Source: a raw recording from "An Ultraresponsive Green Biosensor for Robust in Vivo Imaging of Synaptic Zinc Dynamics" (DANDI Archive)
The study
Many cortical synapses release zinc with glutamate. The authors express hpGRISZ, a genetically encoded green sensor that brightens with extracellular (synaptic) zinc, by AAV in mouse auditory cortex neurons and test whether it can report sound-evoked zinc in vivo.

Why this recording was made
It is one of several mice imaged before and after infusion of ZX1, an extracellular zinc chelator, or of ACSF as control. This is mouse MK0004 (C57BL6/J female, P98), right auditory cortex, 470 nm excitation, ZX1. Top row: before (mean of 12 trials). Bottom row: after (9 trials, begun 75 min after the top row's ended). Left: fluorescence, contrast set separately per row. Right: change (dF/F) from the 1 s before the sound, smoothed, shared contrast: mid-grey none, white +4.1%, black -4.1%. Broadband sound (6-64 kHz, 60 or 70 dB pooled; duration not stated) starts at 1.5 s in both rows. Clip 0-8.4 s, 85 frames, about 0.1 s apart (20 Hz, two averaged). No scale given. Bleaching, movement, stray light and blood flow are uncorrected, so a change, especially one extending outside the window, need not be zinc. Trial averaging hides single trials; the rows are not exactly aligned.

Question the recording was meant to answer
Does fluorescence change around the sound, where and when, and does this differ between the rows?

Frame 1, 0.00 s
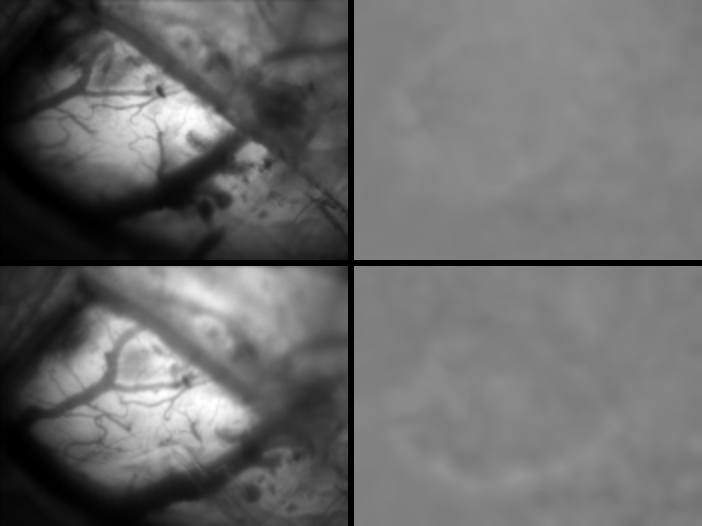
Neurons of the right auditory cortex carry hpGRISZ, which brightens when zinc reaches it outside the cell. In many cortical glutamatergic neurons, the transporter ZnT3 is known to load zinc into synaptic vesicles, so firing can release it with glutamate. Some neurons of the auditory thalamus also contain ZnT3 and release zinc in layer 1 of auditory cortex (PMC10256168), so sound-evoked zinc near the surface could come from both cortical and thalamic endings. ZX1 should bind that zinc before the sensor does, so a zinc-dependent response should shrink in the lower row.

The exposed cortex glows in both rows, consistent with sensor expression plus some tissue autofluorescence. Branching surface vessels cross it as dark lines because haemoglobin absorbs both excitation and green emission. Those vessels matter: active cortex recruits blood within about a second, which can dim the fluorescence without any change in zinc.

The sound is still 1.5 s away, and the cortex is at rest, with dF/F close to zero in both rows. The faint pale rim along the window edge after ZX1 probably reflects slight movement or vessel change rather than release. Since each row's fluorescence has its own contrast, the images cannot show whether ZX1 lowered resting zinc; only the dF/F maps are comparable.

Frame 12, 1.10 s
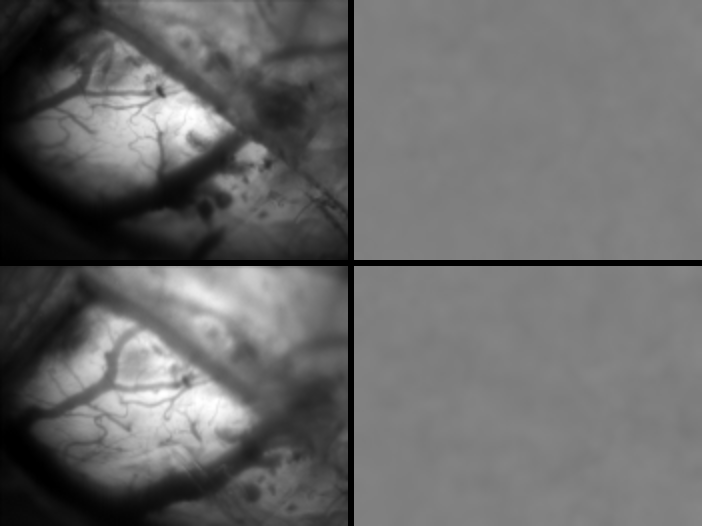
The cortex stays at rest: with the sound still 0.4 s away, neither row shows a patch of auditory cortex brightening or dimming. Spontaneous synaptic release surely continues, but it is not locked to the trial clock, so averaging 9 to 12 trials would largely cancel it.

The faint pale rim after ZX1 fades within about 0.4 s and that map then stays level. Because the rim followed the window's border rather than any cortical area, its loss fits tissue settling or a vessel pulsation better than zinc clearance. Before ZX1 the fluorescence instead slides down steadily, by roughly 0.3% over 1.1 s in cortex and slightly more in tissue beyond the upper window edge. A fall shared with tissue outside the window suggests bleaching or a slow optical or blood drift, and it could carry on under any sound response.

Part of this flatness is built in, since the last 0.6 s belongs to the 1 s reference period. It shows that the averaged background fluctuates far less than the ±4.1% scale, but says nothing about whether ZX1 changed resting zinc.

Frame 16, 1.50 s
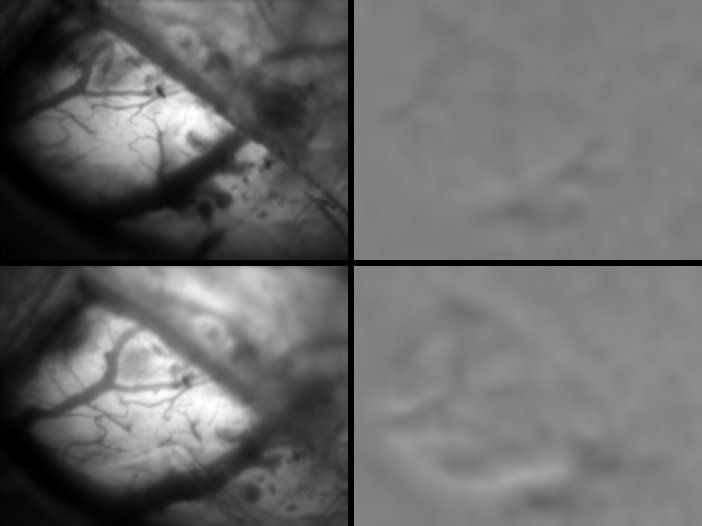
The brain appears to shift slightly as the sound begins, before any zinc response can be recognised. Both dF/F maps stay even through 1.4 s, then within one 0.1 s step light and dark fringes lie side by side along the large vessels and the window border. That pairing is what a small displacement of dark vessels against bright cortex produces, whereas zinc release should brighten a patch of cortex.

Because the fringes survive averaging at sound onset, the movement is probably sound-evoked: mice often twitch within tens of milliseconds of a sound, even below classic startle levels. Blood-flow responses are usually too slow to explain it.

The fringes are stronger after ZX1, especially along the lower window border. A chelator should weaken a zinc signal, so this more likely reflects larger movement or a less stable preparation. Auditory neurons may already be firing and releasing zinc, but no distinct patch of cortex brightens in either row yet.

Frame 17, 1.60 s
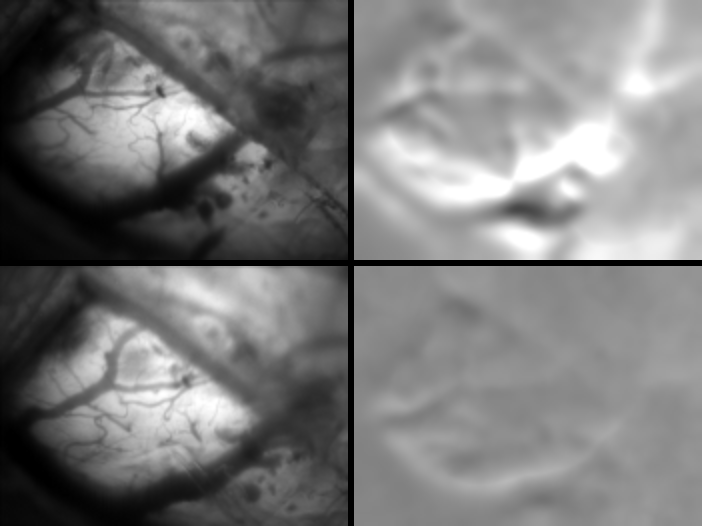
The head or brain of the mouse probably moves sharply about 0.1 s after sound onset before ZX1, and this swamps any zinc signal. Brightening beyond the +4.1% limit appears in a single 0.1 s step. It is strongest along the dark band that bounds the cortex below, a large vessel or possibly a shaded window rim, with a dark patch beside it and a separate bright spot with branches outside the window. The cortex between the vessels, where zinc-releasing synapses should be, rises less but clearly, by about 1% in its middle and 2% toward the border.

That layout fits displacement or tilt, perhaps a startle-like twitch, possibly with stray light raising dF/F most where tissue is dim. Blood flow is probably too slow. A smaller zinc rise could be hidden underneath.

After ZX1 the tissue is also displaced, about half as far, and the whole field brightens faintly, by 0.3 to 0.5% in cortex and more along the lower border and outside the window. The row difference looks like a chelator effect, but its location argues against reading it as lost zinc. It also overturns my suggestion that movement was larger after ZX1; that held only at onset.

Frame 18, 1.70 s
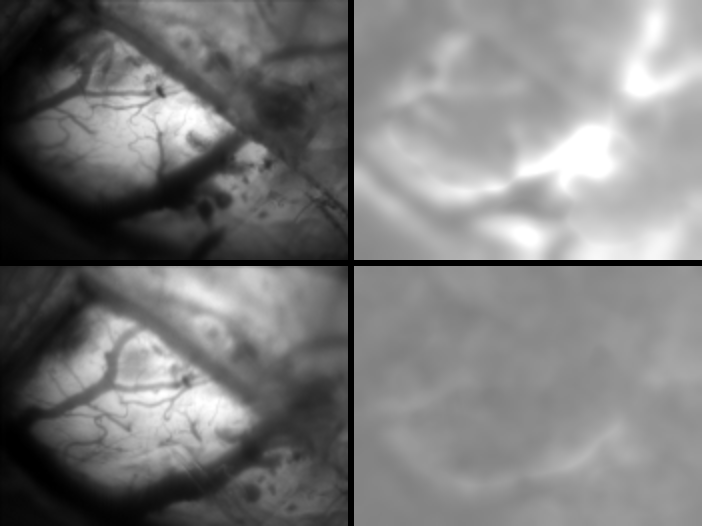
The tissue seems to be moving back after the twitch before ZX1, leaving a second, longer-lasting change. Its displacement roughly halves, the dark patch below the large vessel fades and the brightening along the lower window border weakens. Yet the far end of that vessel stays beyond +4.1%, as does the branched spot outside the window, and mid-cortex is still about 1% up. Displacement alone, which I favoured, no longer covers everything.

The brightening now covers almost the whole field, proportionally most in dim tissue. Across the cortex it averages nearly 2%, but fine cortical detail gains only about 0.4% in contrast, whereas more sensor fluorescence should raise both alike. That favours added or scattered light, although blur or a smaller vessel volume could also lower contrast. A small, diffuse zinc rise could remain within it.

After ZX1 the fringes also fade, leaving a weaker brightening with a similar layout: about 0.3% in mid-cortex, over 1% at the far end of the lower border and around 1% outside the window. The same process probably acts in both rows, at different strengths.

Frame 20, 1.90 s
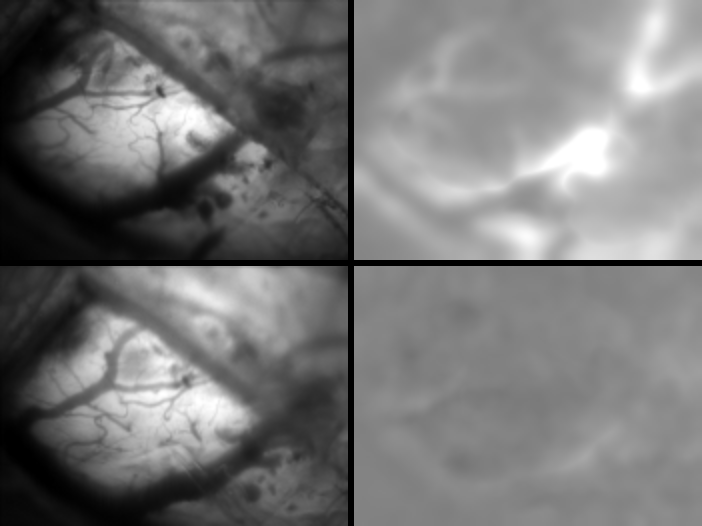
Before ZX1, whatever brightened the tissue after the sound is now subsiding, about 0.4 s after onset. The pallor along the upper vessel and lower window border weakens and the brightest patch at the end of the large vessel shrinks, while the branched spot outside the window dims too. These places fade together with little change in shape, which points to one shared cause, such as slow resettling after the twitch or declining stray light. Separate synaptic zinc sources would not explain the part outside the window.

The cortex between vessels remains about 0.7% above baseline in its middle, against almost none after ZX1, still without a distinct focus. Diffuse zinc release could contribute to that, but so could the same artefact.

After ZX1, the weaker brightening fades as well: mid-cortex is already back at baseline, while the far end of the lower border and the tissue outside stay 0.5 to 0.8% up. A few faint dark spots appear near the window's margins. They could be the first absorption by incoming blood, but are so weak and patchy that residual movement is as likely.

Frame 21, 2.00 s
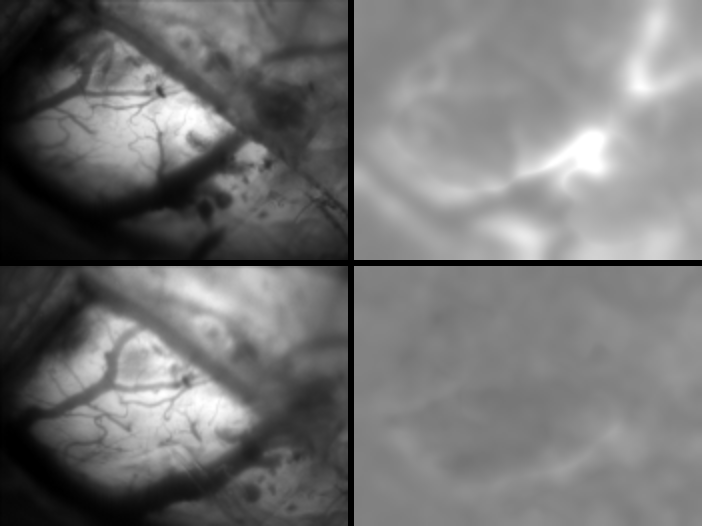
Before ZX1, the change that followed the sound keeps decaying, now about 0.5 s after onset and more slowly than it appeared. It rose within one 0.1 s step; here the saturated area at the end of the large vessel roughly halves, as the branched spot outside the window, the pallor along the upper vessel and the faint rise in mid-cortex all weaken with it. A fast rise and slow fall could describe zinc release and clearance, yet the signal outside the window shares this time course, so slow recovery from the movement or declining stray light remains likelier. The cortex between vessels still forms no bright focus.

After ZX1, faint dark spots near the window's margins remain, and the cortex between the large vessels slips just below baseline, by about 0.1%, while the lower border stays pale. Incoming blood could be starting to absorb light, but so slight a dip could also be residual movement or drift.

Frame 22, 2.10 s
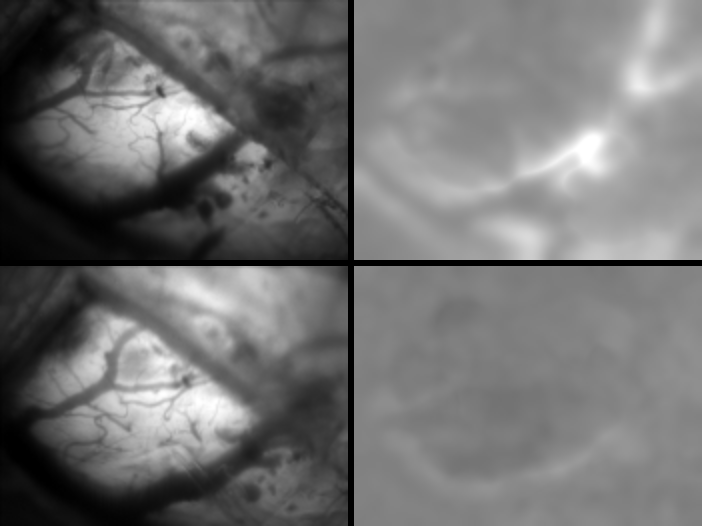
Before ZX1, the tissue keeps recovering from the post-sound disturbance, now 0.6 s after onset. The saturated patch at the end of the large vessel narrows, and the branched spot outside the window and the pallor along the lower border weaken with it, without spreading or moving. This again fits one shared, non-synaptic cause. The cortex between vessels also drifts closer to baseline and forms no bright focus, so any zinc rise there is small or hidden.

After ZX1, the cortex inside the window stays faintly darker than its pale lower border, which now stands out slightly more. Active cortex typically begins to dilate its arterioles around this time, so the added haemoglobin could be starting to absorb light. That would mean neurons still respond to sound with zinc chelated, but the dimming is weak and bleaching or residual movement could also cause it. A faint dark patch near the upper window edge is too slight to interpret.

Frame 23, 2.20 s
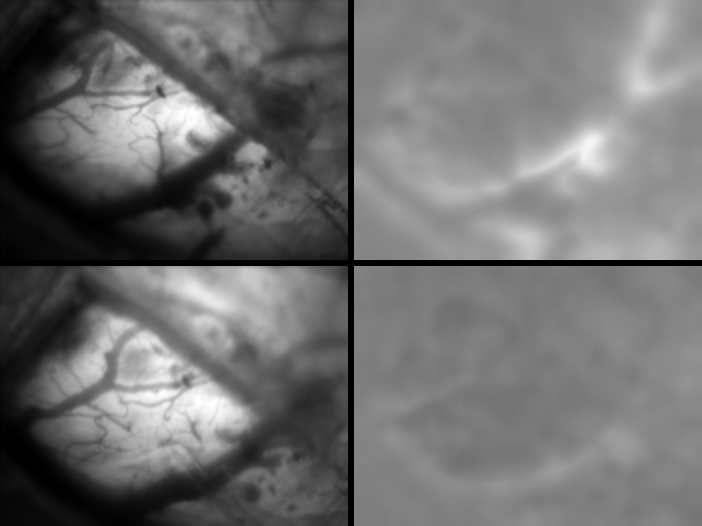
Before ZX1, the tissue keeps settling after the disturbance, now 0.7 s after onset. The patch at the end of the large vessel drops just below the +4.1% limit, and the branched spot outside the window and the lower border dim in step, in unchanged positions. The cortex between vessels still forms no bright focus.

After ZX1, the cortex between the large vessels stays about 0.2% below baseline, while a thin pale line along the upper vessel and a pale patch at the far end of the lower one remain from the brighter state just after the sound. They now stand out because the cortex around them is darker. Incoming blood could be darkening active cortex and leaving already opaque veins relatively pale. However, they lie where both rows brightened after the sound, so the tail of that artefact is at least as likely. The dark patch near the upper window edge persists, making single-frame noise less likely, but its cause remains unclear. None of this resembles zinc release.

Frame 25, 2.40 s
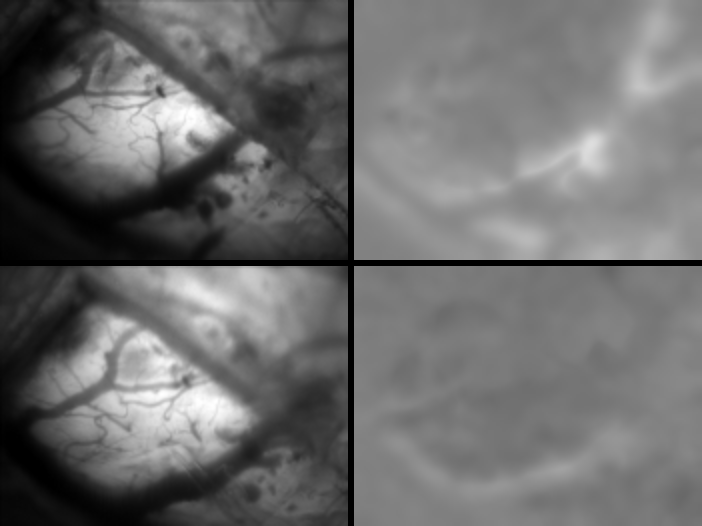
Before ZX1, the tissue continues to recover, now 0.9 s after sound onset. The patch at the end of the large vessel, the branched spot outside the window and the lower border all dim in place. The cortex between vessels comes close to baseline with no bright focus, so no localised zinc rise emerges as the artefact recedes. Incoming blood could add to this dimming, but tissue outside the window fades too, so blood need not be the main cause.

After ZX1, the cortex dims further, to about 0.4% below baseline, and the pale band along the lower window border stands out more beside it, although the far end of the band is still fading. Blood absorption could darken that cortex, but the band lies above baseline, which added blood alone would not produce. A slow tissue shift, perhaps from vessels changing volume, is a plausible guess. The dark patch near the upper window edge persists at about 0.6% below baseline, and tissue outside the window starts to dim as well, so the fall is not confined to sound-activated cortex.

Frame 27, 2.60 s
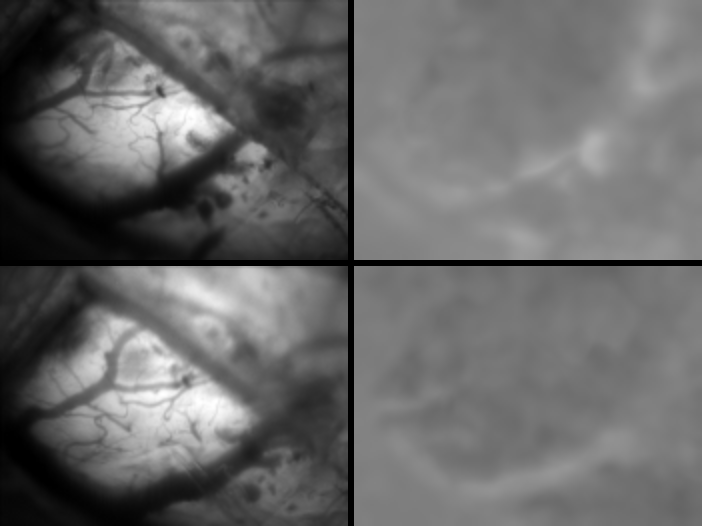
Before ZX1, the disturbance that followed the sound is nearly spent, 1.1 s after onset. The patch at the end of the large vessel, the branched spot outside the window and the lower border all fall markedly within 0.2 s while keeping their positions. The cortex above the large vessel now slips slightly below baseline, so the two rows look more alike. Added haemoglobin in sound-activated cortex is expected at about this time and would dim both rows whether or not zinc is chelated. Yet the darkening before ZX1 also extends beyond the upper window edge, so bleaching or a wider blood change could contribute.

After ZX1, the cortex stays faintly dark with a mottled texture. The pale band along the lower border no longer strengthens and softens slightly, while a pale line with a darker line beside it sharpens along part of the upper vessel, as slight vessel movement or widening would produce. Neither row shows a focal brightening that suggests zinc release.

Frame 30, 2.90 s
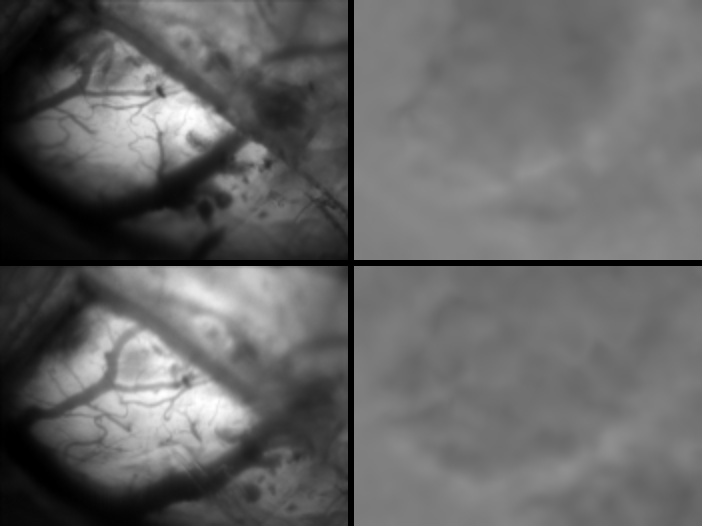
Fluorescence is slipping below baseline in both rows, 1.4 s after sound onset, and added blood is one plausible cause. Before ZX1, the last of the disturbance fades: the patch at the end of the large vessel and the branched spot outside the window are almost gone, and the cortex above that vessel darkens a little further. This fall is no larger than a continuation of the decline already under way before the sound, so it need not be sound-driven. A thin dark line also emerges along the upper vessel, as expected if the vessel widens and its haemoglobin absorbs more light, though a small shift could do the same.

After ZX1, the cortex sits about 0.5% below baseline and the pale lower border softens. That row had no such decline in the second before the sound, so steady bleaching explains its dimming less well. The pale line along the upper vessel largely fades, so the vessel change I suggested there at 2.60 s was not sustained.

Dimming on both sides of chelation fits blood better than a change in zinc, but it is as strong outside the window in both rows, so a wider blood, position or light change may contribute. Neither row shows a focal zinc-like rise.

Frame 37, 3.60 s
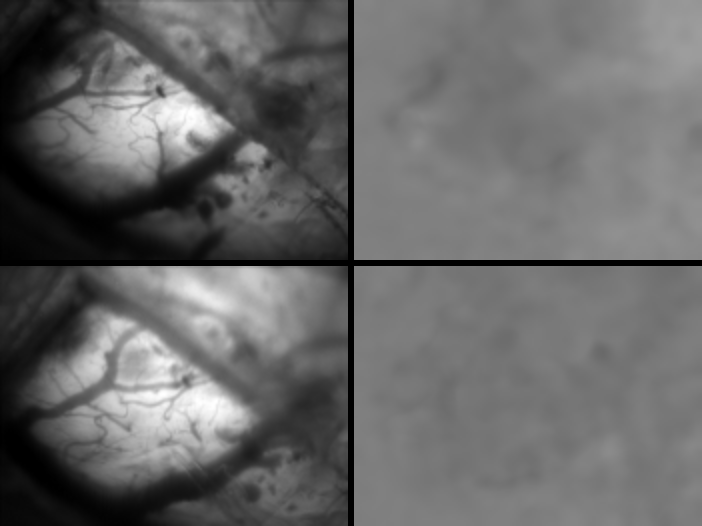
The cortex after ZX1 is drifting back toward baseline by 2.1 s after sound onset, while before ZX1 it is not yet doing so. After ZX1 the faint dimming eases and the pale lower border fades until the window hardly stands out. Bleaching alone would not reverse, so the recovery fits blood volume beginning to fall, though a slow return from movement could do the same.

Before ZX1, the pale remnant along the large lower vessel disappears by about 3.2 s, and a short dark streak then forms near that vessel's far end, softening again by 3.6 s. The dark line along the upper vessel persists. Veins refilling or widening could darken both places, but a small shift of a vessel edge is as plausible. The middle of the cortex stays about 0.3% dark, while tissue beyond the upper window edge climbs above baseline by up to about 0.5%, a change unlikely to be synaptic zinc.

Inside the cortex the rows now differ little, and neither shows a late focal zinc-like rise.

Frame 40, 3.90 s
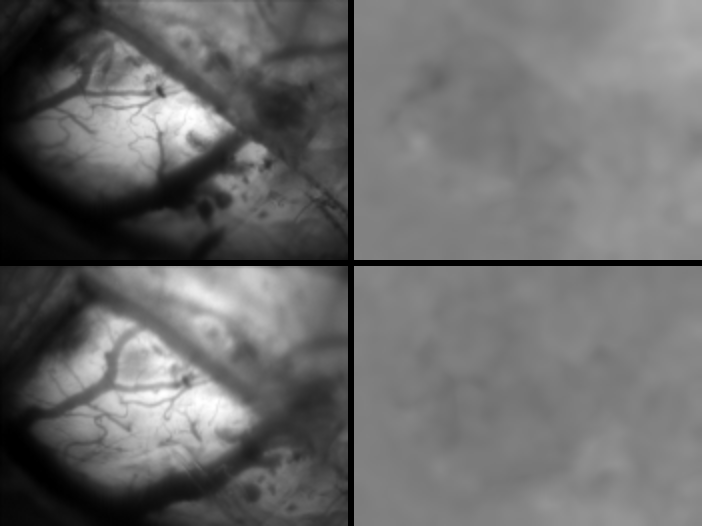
The surrounding tissue is brightening while the exposed cortex stays slightly dark before ZX1, 2.4 s after sound onset. Mid-cortex is about 0.25% below baseline, and tissue across the upper window edge and beyond the large vessel rises to nearly +1%, so that edge now shows as a soft boundary. Extra haemoglobin in sound-activated cortex could explain the dark side. The pale side is outside the window, so zinc release is unlikely there; less blood in that tissue, stray light or slow movement are all possible.

The dark line along the upper vessel persists. The streak near the large vessel's far end sharpens again by 3.8 s, then blurs, so the softening I noted at 3.60 s was fluctuation rather than recovery.

After ZX1, the cortex keeps drifting back, to about 0.2% below baseline, and a faint pale area returns around the far end of the lower border as tissue outside the window also rises past baseline. The slow rise outside is therefore common to both rows, weaker after ZX1. Neither row shows a focal zinc-like rise.

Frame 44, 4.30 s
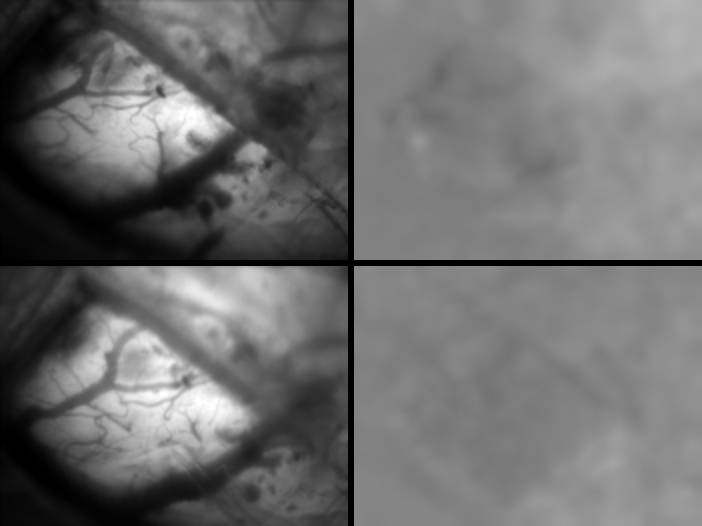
Tissue outside the window keeps brightening in both rows 2.8 s after sound onset, and the cortex recovers with it. Before ZX1, tissue beyond the upper window edge passes +1%, while mid-cortex comes back to within about 0.1% of baseline. A transient rise in blood volume could fall away like this, but the larger rise outside suggests that a wider drift in blood, light or position lifts the cortex too.

The streak near the large vessel's far end returns by 4.0 s and this time persists. It lies along the vessel's margin, where a small widening would put absorbing blood over bright cortex; no clear pale partner appears beside it, which slightly favours widening over displacement, though an edge shift is not excluded.

A small pale spot, about +0.6%, also persists inside the window among fine branches below the upper vessel. It is the most focal brightening within the cortex now, but its late timing and place beside vessels make local narrowing or a shift likelier than synaptic zinc.

After ZX1, mid-cortex nears baseline too, and the pale area near the lower border grows. A thin dark line along the upper window edge stands out only at the end, probably from slight movement.

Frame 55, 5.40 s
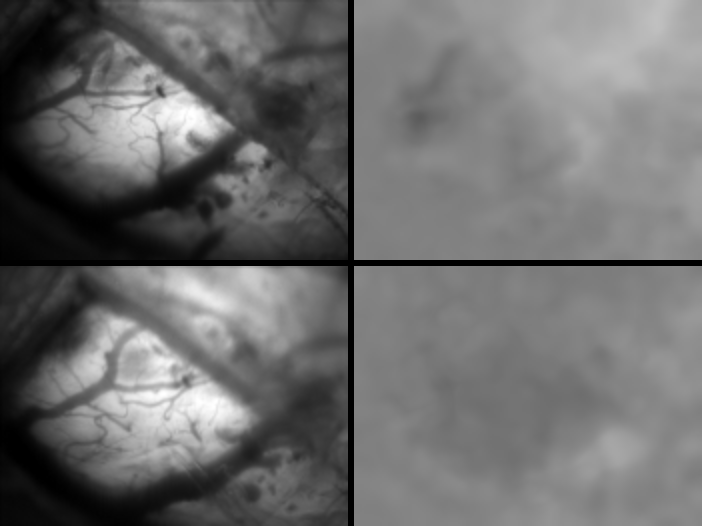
A slow brightening outside the window dominates before ZX1, 2.9 to 3.9 s after sound onset: tissue beyond the upper window edge peaks near +1.7% around 5.0 s. Most of the cortex is now back at baseline or just above, so any earlier blood-related dimming has ended there. The exception is a dark spot that grows over about 0.7 s among the fine branches below the upper vessel, to about -1.2%, then holds, while the line along that vessel persists. Local filling or dilation would fit. The adjacent pale spot fades at about 5.0 s; since the two coexisted for a while, a slight tissue shift could also contribute.

The streak near the large vessel's far end fades after 4.8 s as a pale patch appears beside it. That weakens the widening I favoured at 4.30 s and makes an edge shift more plausible.

After ZX1, the cortex nearly recovers by 4.8 s, then darkens again to about -0.4%, and a pale patch near the far end of its large vessel becomes compact and lasts. Brightening near the same vessel in both rows, persisting under the chelator, argues against synaptic zinc there.

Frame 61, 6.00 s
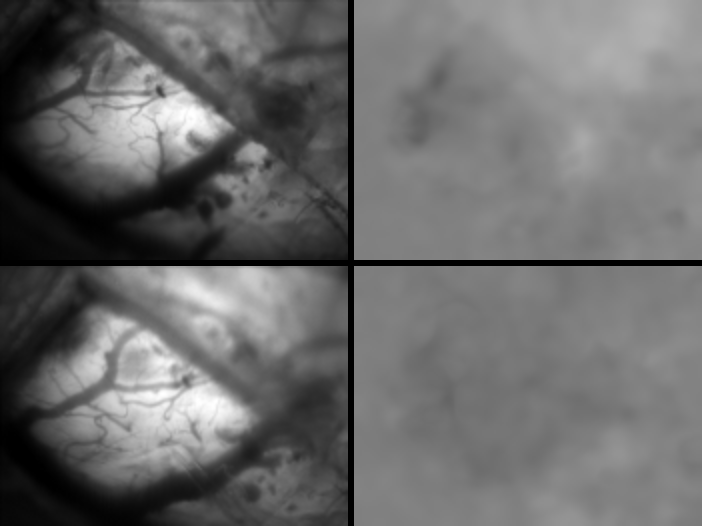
The two rows differ in the cortex 4.5 s after sound onset: it lies about 0.4% below baseline after ZX1 but at baseline before ZX1, where tissue outside the window is slowly losing its brightness. Blood volume could be cycling in the lower row, as small vessels often do spontaneously, though drift is not excluded. Before ZX1, the dark spot among the fine branches becomes broader and less deep, nearly joining the line along the upper vessel. That spread along connected vessels slightly favours filling or dilation over one rigid shift, although uneven tissue movement could do the same. The pale patch near the large vessel's far end weakens, then returns as a compact spot by 6.0 s, so it fluctuates rather than builds.

After ZX1, the pale patch near that vessel's far end fades unevenly to about a third of its strength, so its persistence, noted at 5.40 s, was temporary. The cortex beside it stays dim, which suggests that the patch had a separate, local cause, perhaps a vessel-edge shift. Neither row shows a zinc-like focus in cortex away from large vessels.

